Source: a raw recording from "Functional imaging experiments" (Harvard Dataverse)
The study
Two-photon imaging of mushroom body output neurons (MBON03, MBON04 or MBON22) in 27 tethered flies, each recorded in five 5-min trials. In most flies the trials fall before, during and after a second, freely moving fly is present; flies were single- or group-housed (inferred from file labels). The collection was made to compare neural activity and behaviour across these conditions.

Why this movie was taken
It is epoch 1 of 5, 10 min after mounting, from a single-housed fly never given a second fly; the first, alone trial is each fly's control. Head-fixed adult female on an air-supported ball; walking is not shown and there is no timed stimulus. MBON03 (MBON-beta'2mp) neurites express GCaMP6s and tdTomato. One field, three panels. Top, green: GCaMP6s (calcium). Middle: GCaMP6s dF/F, black (0 or less) through purple and orange to pale yellow (2 or more); F0 is each pixel's 20th percentile. Bottom, magenta: tdTomato, calcium-insensitive. Single plane, 0.311 µm/pixel, orientation unknown; 300 frames 1 s apart, each a mean of 8 raw frames, rigidly aligned and smoothed. Drift, deformation and bleaching are uncorrected, so changes shared with tdTomato may not be calcium. The authors excluded the first minute because laser-scanning onset appeared to affect fluorescence.

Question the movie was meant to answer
Does calcium in MBON03 neurites change over 5 min in a fly that is alone, and if so when and where?

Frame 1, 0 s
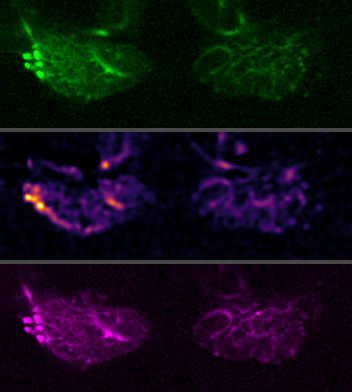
Each mushroom body output neuron here gathers signals from many Kenyon cells. From other work, MBON03 is a glutamatergic neuron, one per hemisphere, whose dendrites occupy the medial and posterior part of the β'2 zone opposite its cell body; its main axon stays on the dendrite side and a minor branch serves the other side [PMC4273437]. There it receives cholinergic Kenyon cell input, which dopamine neurons can strengthen or weaken, and activating it together with related output neurons makes flies avoid [PMC4416108]. Spikes and synaptic input let calcium in, brightening GCaMP6s, while tdTomato reports only how much neurite lies in the plane. This trial asks how that calcium behaves in a fly that is alone, the baseline for later company.

Two meshworks of fine neurites are visible, probably the arbors of the two hemispheres. One carries a cluster of compact, bright profiles at its edge and a thick branch inside; the other shows a looping neurite and thinner processes. Both reporters share most of this pattern, so those bright profiles mostly reflect dense or thick neurite, not necessarily high calcium.

GCaMP6s dF/F is modestly raised across both arbors and highest in the cluster and along the adjoining rim. I would not call this firing yet: one rim is raised while patches along the opposite side sit at zero, as displaced tissue would produce, and laser onset can affect this first minute.

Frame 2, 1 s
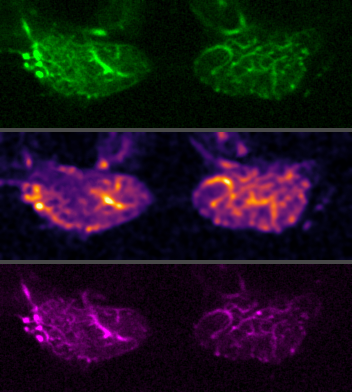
Calcium now appears to be rising through both MBON03 arbors at once. Within one second GCaMP6s dF/F climbs from modest to well above 1 along the looping neurite and branches of one arbor, and along the thick branch of the other. GCaMP6s about doubles in the looped meshwork while tdTomato gains only about a tenth, some of which may be GCaMP6s light spilling into its channel, so extra neurite in the plane cannot explain the gain. Small shifts in the tissue probably account for the vanished zero patches and some sharper branches.

The compact cluster was already high and gains little, so the rise belongs mainly to the meshwork. A rise across whole arbors suggests widespread Kenyon cell input, spikes opening calcium channels throughout the neurites, or both; GCaMP6s cannot separate these. The two sides rising together points to a shared drive, possibly arousal or movement. A response to laser onset is likelier: in all four of this fly's other trials the thick-branch arbor also peaks within about 3 s of scan start, and in three of them the looped arbor does too.

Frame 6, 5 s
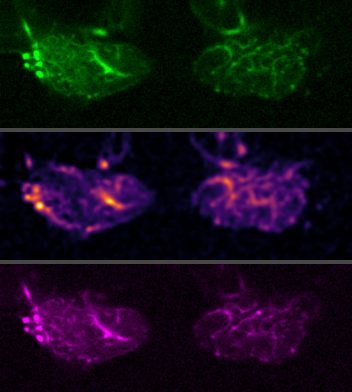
MBON03 calcium has peaked and roughly halved in both arbors, making this a brief shared transient rather than a step to a new level. GCaMP6s dF/F peaks at 1–2 s in both meshworks and drops to about half by 5 s, while tdTomato barely changes. Loss of neurite from the plane therefore cannot account for the fall. More likely the drive weakened and pumps and exchangers cleared the calcium; GCaMP6s unbinds slowly enough to stretch the apparent decay.

The thick branch keeps more of its signal than the fine processes, as slower clearance in a neurite with less membrane per volume would produce. The neurites just outside the looped arbor peak later, near 3 s, but have also halved by 5 s. The rim beside the cluster rises and falls with the meshwork, so it carries real calcium as well as any displacement. The compact cluster changes least, and its already raised dF/F probably includes displaced tissue. A transient reaction to laser onset still fits.

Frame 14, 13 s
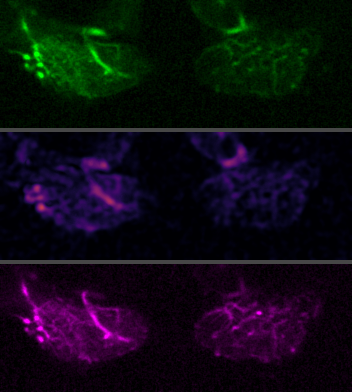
MBON03 calcium does not decay smoothly. The thick-branch arbor makes a second, smaller rise of its own, peaking at 8 s with dF/F in its deeper meshwork up by about half, while the looped arbor stays near its 5 s level. tdTomato changes little, so input or spiking probably recurred on one side; indicator unbinding alone should give a steady decay. Both meshworks then fall steeply from 9 to 12 s. By 13 s the looped one is near the bottom of the scale, while the thick-branch one keeps a weak signal.

The neurites outside the looped arbor regain signal between 6 and 10 s while its meshwork fades, so their late calcium reflects renewed entry or displacement rather than slow clearance. The thick branch also stays raised.

Most tdTomato meshwork persists, so the general fall is calcium. The plane has shifted, however: the loop fades somewhat in tdTomato, and the thick branch now appears to continue into a hook leaving the arbor, probably its trunk. The cluster fades in both reporters as tissue moves, so displacement adds to its decline.

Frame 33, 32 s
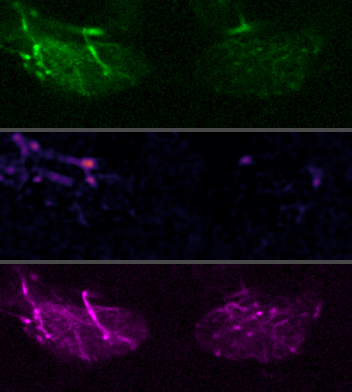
MBON03 calcium settles to a low level, but its compartments get there at different times. GCaMP6s dF/F in the looped arbor's meshwork is near zero by 16 s and stays close to it, while its tdTomato neurites remain in view, so input or spiking there has probably subsided. The other meshwork keeps a weak signal until 29 s and loses most of it by 32 s. Its tdTomato pattern is rearranged at that step but its overall tdTomato hardly changes, so part of this last drop is probably calcium.

The brightest point of the hook peaks at 19 and 26 s and weakens between, with the compact cluster wavering alongside it, which suggests the tissue is moving through the plane. After 29 s, however, the hook dims while its tdTomato stays strong, so calcium there probably falls too. The neurites outside the looped arbor stay raised until 26 s and then fade by 30 s, well after the meshwork beside them fell silent. That delay is too long for simple clearance and suggests input or calcium entry of their own. The patches left at 32 s mostly follow shifted neurites.

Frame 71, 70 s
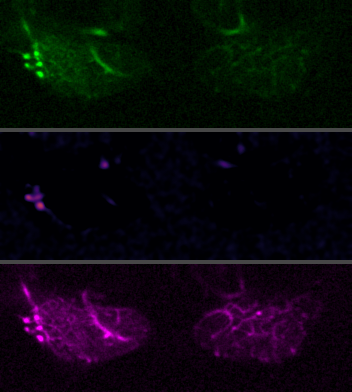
Both MBON03 arbors have probably stayed near rest, with no second strong shared transient. GCaMP6s dF/F is close to zero through both meshworks from 57 s, into the period after the first minute, when laser onset matters less. The looped arbor flickers weakly near 38 s, too little to call a response.

The tissue moves between two positions. At 51 and 70 s the compact cluster sharpens in both reporters and its dF/F rises, strengthening displacement as the explanation. The loop also returns to the plane in tdTomato at 70 s, yet its dF/F is near zero. Since having the loop in the plane does not by itself raise dF/F, the early transient was probably real calcium, although bleaching may add to the difference.

The trunk and neighbouring neurites fade gradually from 32 to 45 s and stay weak at 57 s, when tdTomato largely regains its earlier arrangement. Slow calcium decline, bleaching or subtle drift could explain this.

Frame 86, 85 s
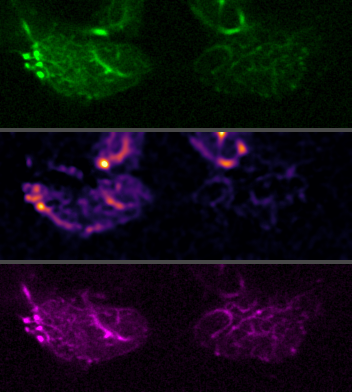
MBON03 calcium rises again from 83 s in nearly every labelled compartment, ending a silence both arbors had kept since about 35–57 s. GCaMP6s climbs most in the neurites just outside both meshworks and at the hook by the trunk, strongly along the rim and in the thick-branch arbor, and only faintly in the looped arbor. Drive or calcium entry therefore differs between compartments, unlike the strong early rise in both meshworks. The outer neurites may be axonal, or belong to other labelled cells; their identity is not shown.

The tissue also moves: the loop sharpens in tdTomato and the upper trunk fades. Yet tdTomato at 70 s was almost the same, and since then GCaMP6s has about doubled in the thick-branch meshwork, rim and hook and gained about 40% in the cluster, while tdTomato there rose by less than a tenth. Most of this is therefore calcium, including at the rim and cluster. Outside the looped arbor GCaMP6s rises about 2.5-fold and the faint tdTomato by a fifth, so displacement is at most a minor part. Coming well after laser onset, this event suggests spontaneous drive, perhaps linked to movement.

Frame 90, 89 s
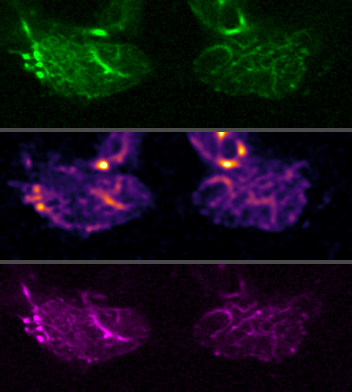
Calcium now rises throughout the looped MBON03 arbor, turning the event that began elsewhere into a broader one. The looped meshwork stays weak until 87 s, then GCaMP6s dF/F jumps at 88 s and climbs further by 89 s along the loop, the branches and the fine processes together. tdTomato does not brighten to match, so this is probably real calcium, from widespread Kenyon cell input, spiking or both.

The outer neurites and the thick-branch meshwork both led this arbor by about four seconds, so the compartment difference I described at 85 s is partly one of timing. Such a lag is long for spikes spreading through one neuron. The outer neurites beside the looped arbor may carry local drive, belong to other labelled cells, or include the minor axon branch of the opposite MBON03, which other work places on this side [PMC4273437].

The tissue shifts briefly at 87 s, just before the jump, so a body movement or arousal may accompany the drive. Because it had already risen, the thick-branch arbor gains less now: its meshwork fills in more evenly while the rim weakens, a change that probably mixes calcium with displacement.

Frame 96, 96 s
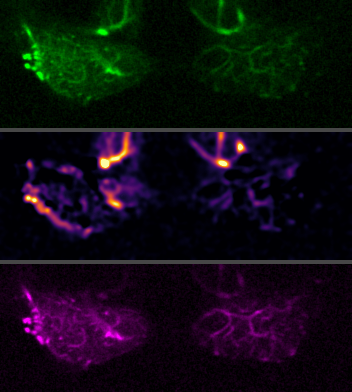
Calcium in both MBON03 meshworks is falling again, so the broad rise was a transient of only several seconds. GCaMP6s dF/F holds to about 91 s, drops at 92 s and weakens further by 95 s in the looped arbor. tdTomato keeps nearly the same pattern through 93 s, so the first drop is probably calcium: Kenyon cell input or spiking eased and pumps cleared the ions.

The outer neurites stay high throughout, dipping only slightly, so they both led and outlast the looped meshwork. That favours sustained local drive or separate cells over one shared spike train.

At 96 s the tissue shifts: tdTomato branches rearrange and the thick branch breaks up. The patchy dF/F and bright rim therefore mix calcium with displacement, as probably does the sudden brightening beyond the hook. The hook now continues into a curved process mirroring the other side's outer neurites, so it may be their counterpart rather than the trunk I proposed.

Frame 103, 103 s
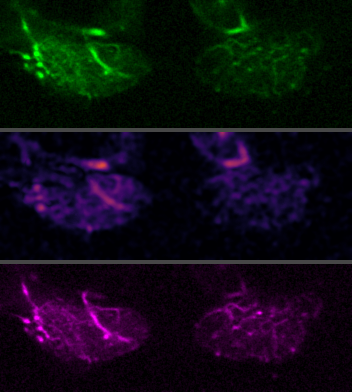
Calcium in both MBON03 meshworks probably starts rising again after the last transient has subsided. GCaMP6s dF/F falls to a low level by 101 s, then a weak, diffuse signal fills both arbors together at 102 and 103 s, stronger in the thick-branch arbor. tdTomato changes little over those two seconds, so renewed Kenyon cell input or low-rate spiking fits better than displacement alone.

The outer neurites fade steadily from 96 s and do not join this rise, whereas they led the previous one. Their calcium is therefore at least partly independent of the meshworks', although the tissue also moves during their fade.

Displacement probably explains the bright rim, which disappears as the tdTomato pattern shifts back. The thick branch is again continuous and seems to bend into the hook, which reopens my trunk interpretation; the hook could join the dendrites to the outer process, though one plane cannot prove it.

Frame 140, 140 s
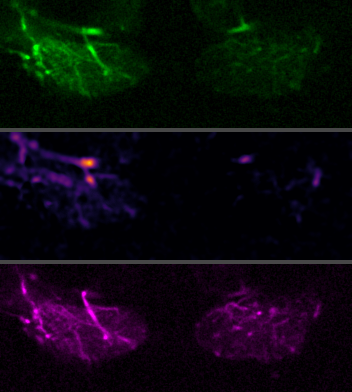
MBON03 calcium rises strongly in the looped arbor while the other arbor keeps a low, fluctuating signal with no matching peak, so the two sides can behave independently. The faint rise I noted at 103 s does not build directly: the looped meshwork is almost silent at 109–111 s, recovers by 115 s, becomes bright throughout by 120–121 s, is weak at 128 s and reaches rest by 136 s. Its tdTomato pattern barely changes around the peak, so this is probably calcium. Stronger Kenyon cell input or spiking on that side fits better than a purely shared arousal signal, although neither was measured.

The neurites outside the looped arbor are already raised before this peak and stay raised until 133 s. They then fall to near zero within about two seconds, as the meshwork loses its last signal and before the tissue moves. That drop is therefore probably calcium, with both compartments losing their drive together. Their otherwise separate timing again suggests local regulation or other labelled cells. The thick-branch meshwork keeps its weak signal about five seconds longer.

By 140 s the tissue has shifted: a rim process beside the looped arbor and a branch across the opposite meshwork strengthen in both reporters. Displacement probably explains those patches.

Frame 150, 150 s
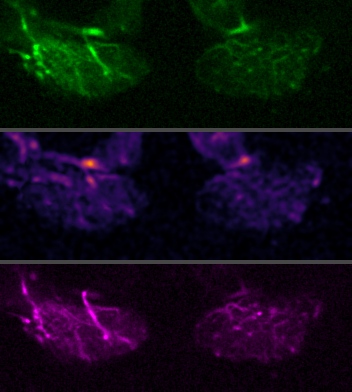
Calcium in MBON03 rises again on both sides at once, after a pause in which both arbors reached rest. The weak GCaMP6s dF/F left in the thick-branch meshwork drains away by about 145 s. Faint patches return in both arbors at 148 s, and at 149 s a low, even signal steps up through both meshworks together and holds at 150 s. tdTomato keeps nearly the same pattern, so this is unlikely to be neurite moving into the plane. A modest shared input or low-rate spiking fits, in contrast to the one-sided event near 121 s.

The neurites outside the two arbors rise together as a matching pair, this time with the meshworks rather than several seconds ahead. They could be MBON03 output zones, and their variable timing suggests a link to the meshworks that local drive can modify. tdTomato is too faint there to exclude movement.

The cluster fell silent with the meshworks. The hook and rim process stayed raised, which supports displacement as one source of those patches. The hook's GCaMP6s nevertheless dropped by about a quarter during the pause, with little tdTomato change, and recovered with the rest, so it carries calcium too.

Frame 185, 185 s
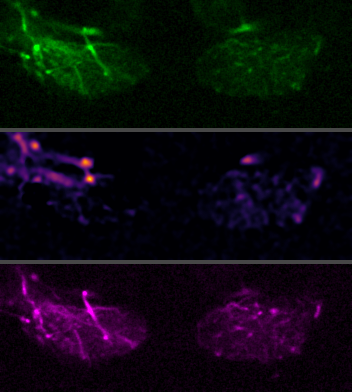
MBON03 calcium rises again near 173 s, in both arbors but more strongly in the looped one, and has mostly fallen by 179 s. The low shared signal at 150 s first wanes to about 162 s and recovers slightly at 167 s. GCaMP6s dF/F then climbs throughout the looped meshwork and moderately in the thick-branch meshwork, while tdTomato changes little. This is probably calcium: input or spiking shared by both sides but stronger on one, between the one-sided event near 121 s and the matched rise at 150 s.

The neurites outside the looped arbor brighten with its meshwork, while their counterparts stay weak, so outer and inner calcium can be linked within one side.

By 179 s the tissue has shifted: the rim process sharpens in tdTomato and the loop breaks up, so displacement mixes with the fall. The rim process then waxes and wanes in both reporters together, as moving tissue would. The hook instead dims by 185 s with little tdTomato change, so calcium there probably falls along with the meshworks.

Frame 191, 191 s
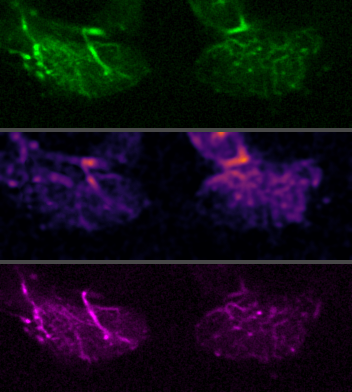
MBON03 calcium jumps across the looped arbor at 191 s, after the neurites just outside it had been gaining signal since about 187 s. Its meshwork stays weak through 190 s. GCaMP6s dF/F then rises within one second along the loop and most branches, and further in the outer neurites, while tdTomato hardly changes. This is probably calcium, from a sudden increase in Kenyon cell input, spiking or both.

The outer neurites also led near 82–89 s, so modest local drive may precede arbor-wide recruitment, though they could still be other cells. Tissue movement may contribute to their slow gain, because the upright process there sharpens over the same seconds.

The thick-branch meshwork fills in earlier, at 187 s, eases by 190 s and recovers slightly at 191 s. Its first step coincides with a tissue shift that dims the rim and cluster, so it probably mixes calcium with displacement. The stronger jump on the looped side again favours side-specific drive over a purely shared signal.

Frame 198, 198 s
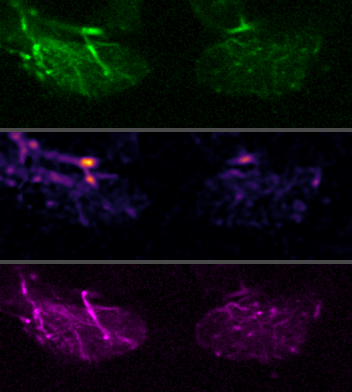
Calcium in the looped MBON03 arbor completes another transient of several seconds and returns close to rest. GCaMP6s dF/F climbs past its 191 s level to peak at 192–193 s, strongest along the loop and neighbouring branches. It fills the initially weak inner edge, facing the other arbor, by 193 s, then declines stepwise to near zero by 198 s. tdTomato neurites largely remain in view, so the fall is probably calcium: Kenyon cell input or spiking eased while pumps cleared the ions.

The outer neurites rise and fade with this meshwork, unlike the events near 89 and 121 s, when they outlasted it. Their coupling therefore varies, which fits output processes sharing the arbor's drive but open to local control, or other cells with partly shared input.

The thick-branch meshwork stays weak, so this drive is strongly one-sided. At 198 s a small tissue shift accompanies a brighter hook and rim process, and probably contributes to both.

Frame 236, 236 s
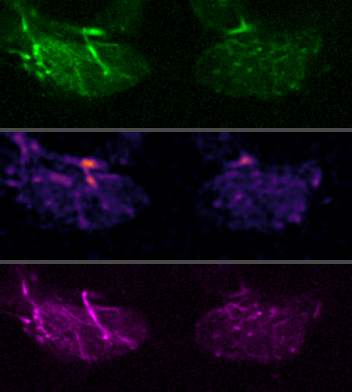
Calcium in MBON03 falls to rest in both meshworks by about 201–203 s, then returns as a low, flickering signal rather than an abrupt jump like the one at 191 s. Both meshworks recover together between 204 and 208 s, the looped one slightly first. The thick-branch arbor then holds a faint, fairly steady level. The looped arbor falls silent again by 210 s and makes further weak pulses near 219, 227 and 236 s. tdTomato is arranged much as at 198 s, so displacement is unlikely to explain these even gains. Modest Kenyon cell input or low-rate spiking would fit, sustained on one side and intermittent on the other.

The outer neurites on both sides rise with the meshworks at 205–207 s and stay raised until about 233 s, including while the looped meshwork is silent, then weaken by 236 s. This again suggests local drive or other labelled cells, though tdTomato is too faint there to exclude movement.

The hook also gains GCaMP6s to about 225 s with little change in its tdTomato, so calcium probably rises there, whereas the cluster varies with the tissue in both reporters.

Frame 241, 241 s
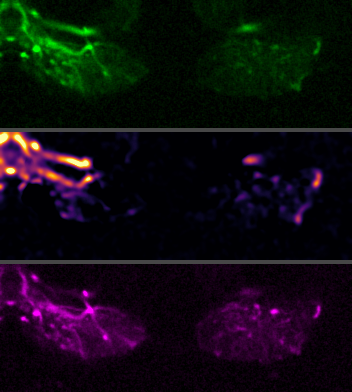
The low calcium in the looped MBON03 meshwork falls back, while the brain moves through the imaging plane. GCaMP6s dF/F there fades from 237 to 240 s although most of its tdTomato neurites are still in place, so the latest weak pulse was brief and input or spiking probably eased again. In the thick-branch arbor the deeper meshwork hardly changes. Its inner end darkens as tdTomato there also weakens, so a fall in calcium is less certain on that side.

The bright dF/F that follows is mainly displacement. A thick curved neurite comes into view along the upper edge of the thick-branch arbor in both reporters, the cluster breaks up and leaves a zero patch, and the opposite rim process sharpens as the loop disappears. The shift builds from about 238 s and is largest at 241 s.

The curved neurite meets the thick branch at a node, suggesting a main dendritic branch point. The process beyond the hook also brightens in both reporters, so most of its gain is displacement too.

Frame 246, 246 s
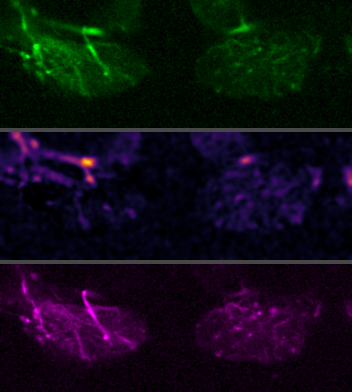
The brain settles partway back toward its earlier position, and a low calcium signal probably returns to the looped MBON03 arbor as it does. The curved neurite thins from 242 s, and at 245 s a larger step makes the thick branch continuous again in both reporters while GCaMP6s dF/F in the hook and rim drops sharply. That drop is therefore mostly displacement, and the zero patch beside the cluster shows that the return is incomplete. The branch now meets the hook's bright end, supporting my trunk interpretation.

In the looped arbor, patchy dF/F becomes faint and even at 245 s, then strengthens at 246 s with little tdTomato change over that last second. Weak Kenyon cell input or low-rate spiking would fit. The thick-branch meshwork instead gains a faint signal at 242 s and loses most of it by 245 s.

Broad, diffuse areas beyond both arbors also brighten at 245–246 s. They may contain fine output terminals, but their tdTomato is too faint to exclude movement.

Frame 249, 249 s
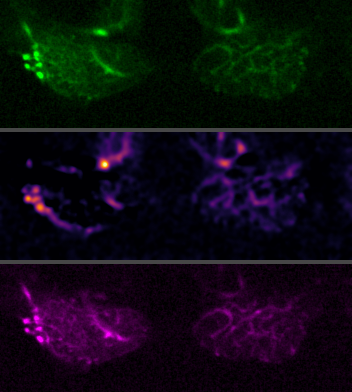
Low calcium spreads through the looped MBON03 arbor before the brain shifts again. At 247 s GCaMP6s dF/F fills its meshwork more evenly while tdTomato hardly changes, supporting the weak Kenyon cell input or low-rate spiking I proposed at 246 s. The thick-branch meshwork stays near rest, so this modest drive again favours one side.

The tissue then moves in two steps, at 248 and 249 s, toward the position seen near 51 and 70 s. The cluster sharpens and the loop returns in both reporters, while the process along the opposite arbor's upper edge disappears. The bright cluster, rim and branch-shaped dF/F at 249 s are therefore mostly displacement, and whether the looped arbor's calcium is now falling cannot be judged.

The hook's bright end now joins a curved outer process, mirrored on the other side, which suggests a route from dendrite to output. The diffuse areas I linked to terminals may partly have been these neurites out of focus.

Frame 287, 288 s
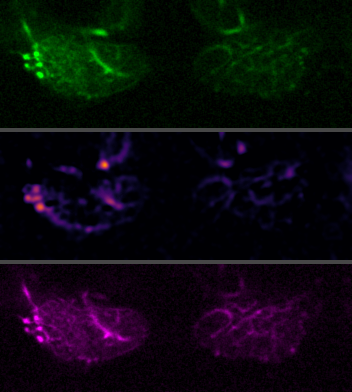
MBON03 calcium keeps fluctuating at low to moderate levels while the brain mostly holds its displaced position, with a shared dip near 265 s and another by 288 s. The loop and cluster remain in tdTomato throughout, so the branch pattern in GCaMP6s dF/F still reflects displacement, but its waxing and waning is probably calcium. The looped meshwork is raised at 253–255 s, low by 262 s, recovers at 268–274 s and fades again by 288 s. The thick-branch arbor is still raised at its inner end at 262 s, falls at 265 s and peaks at 273–276 s. Kenyon cell input or spiking therefore seems partly shared between sides, with some difference in timing.

The outer neurites join the shared dip. On the looped side they are high from 253 to 258 s, collapse to near zero by 265 s, return to the same height by 270 s, decline slowly and are low again at 287 s. Their faint tdTomato changes far less, so most of this is calcium, and a drive common to meshworks and outer neurites on both sides would explain the dips. The thick branch extends farther toward the hook in tdTomato from about 265 s, so slight drift still contributes there.

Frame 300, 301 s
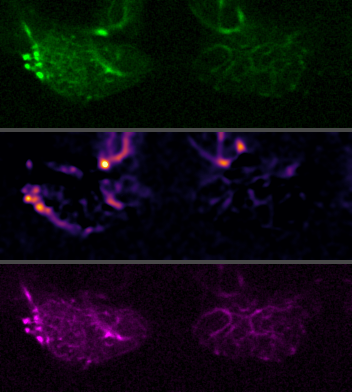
Calcium in the looped MBON03 arbor makes one more transient of several seconds before the trial ends. GCaMP6s dF/F climbs through its meshwork from 289 s, peaks near 292 s, including fine processes, and is mostly gone by 297 s. Some branches shift in tdTomato meanwhile, so displacement shapes part of the pattern. Yet the loop stays in view at 301 s while its dF/F is low, so the rise and fall were probably calcium. The thick-branch meshwork gains little, again suggesting side-specific input or spiking.

The outer neurites on the looped side rise with its meshwork and keep part of their gain, and both outer pairs are bright at 301 s while the meshworks are low. Local drive or separate cells remain possible, though movement is hard to exclude there.

MBON03 calcium in this lone fly therefore fluctuates without timed stimulation or company: brief transients, sometimes shared, sometimes one-sided, on a low level that has mostly stayed above the silence of 57–82 s. Whether they accompany walking or arousal cannot be told here.

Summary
MBON03 gathers Kenyon cell input across its dendrites. From other work, dopamine adjusts those synapses, and activating MBON03 with related output neurons drives avoidance [PMC4416108]. Here, two neurite arbors, probably one per hemisphere, rose together at 1–2 s and were low by 13 s, probably a reaction to laser onset. Calcium then sank everywhere, with both meshworks silent around 57–82 s. From 83 s it rose in the outer neurites, hook and thick-branch arbor, and reached the looped meshwork at 88–91 s. Afterwards both arbors mostly kept a low, fluctuating level above that silence, with returns near rest around 140–147 and 201–203 s. Larger events peaked near 121, 173, 192 and 292 s, mainly or most strongly in the looped arbor, and weak shared rises came near 149 and 206 s. Changing Kenyon cell input or spiking probably drove these rises, and pumps then cleared the calcium. The brain also shifted repeatedly through the plane. This shapes the pattern in the cluster, rim and hook, but where tdTomato positions match, these too are brighter after 83 s.

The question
Partly answered. MBON03 calcium very probably changes in this lone fly, in two ways: transients of several seconds, and a slower switch from about half a minute of silence to a raised level. At matched tdTomato positions, GCaMP6s after 83 s is about 1.5 to 2 times its quiet level in both meshworks, while tdTomato is unchanged or lower. The clearest transients are in the looped meshwork at 87–92, 115–134 and 190–198 s, where tdTomato changes little. The 1–2 s transient falls within the minute the authors excluded and recurs at scan start in this fly's other trials, so it should not be read as spontaneous. Silences of roughly 25 to 50 s also appear late in two of those trials, so this one need not be settling after laser onset. Timing is clearer than location. One fly cannot show what is typical, and the cause remains unmeasured.

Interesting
The two arbors are only partly coupled: near 121 and 192 s the looped side rises strongly while the other stays weak. After the first minute the sides correlate at about 0.66 here and 0.69–0.94 in this fly's other trials, so one-sidedness is not a fixed property. Lateralised Kenyon cell or dopamine input could explain it. I am moderately confident, since the sides may lie at different depths. Volumetric imaging of both sides with ball tracking would test it.

Neurites outside the arbors sometimes lead (83–88 s), outlast (96 s) or rise with (192 s) the looped meshwork, and near 265 s they dip with everything else. They could be MBON03 outputs under local control, the crossing minor axon of the opposite MBON03 [PMC4273437], or other cells; one MBON03 driver can also label neighbouring output neurons [PMC4273437], and the driver here is unknown. Confidence in the variable timing is moderate, in their identity low. Single-cell labelling, then simultaneous imaging of dendrite and axon, would decide.

The brain returns to similar positions: tdTomato at 0, 70 and 301 s forms one group, 140 and 236 s another. I am confident of this recurrence. Its cause, perhaps posture, proboscis or gut movement, is a guess. Some rises coincide with shifts (83–88, 149 s), but over the whole trial tissue movement does not reliably accompany calcium rises. Two of this fly's other trials show a clearer link, and walking raises activity across much of the fly brain [PMC10168698]. Body video with volumetric, motion-corrected imaging would test it.

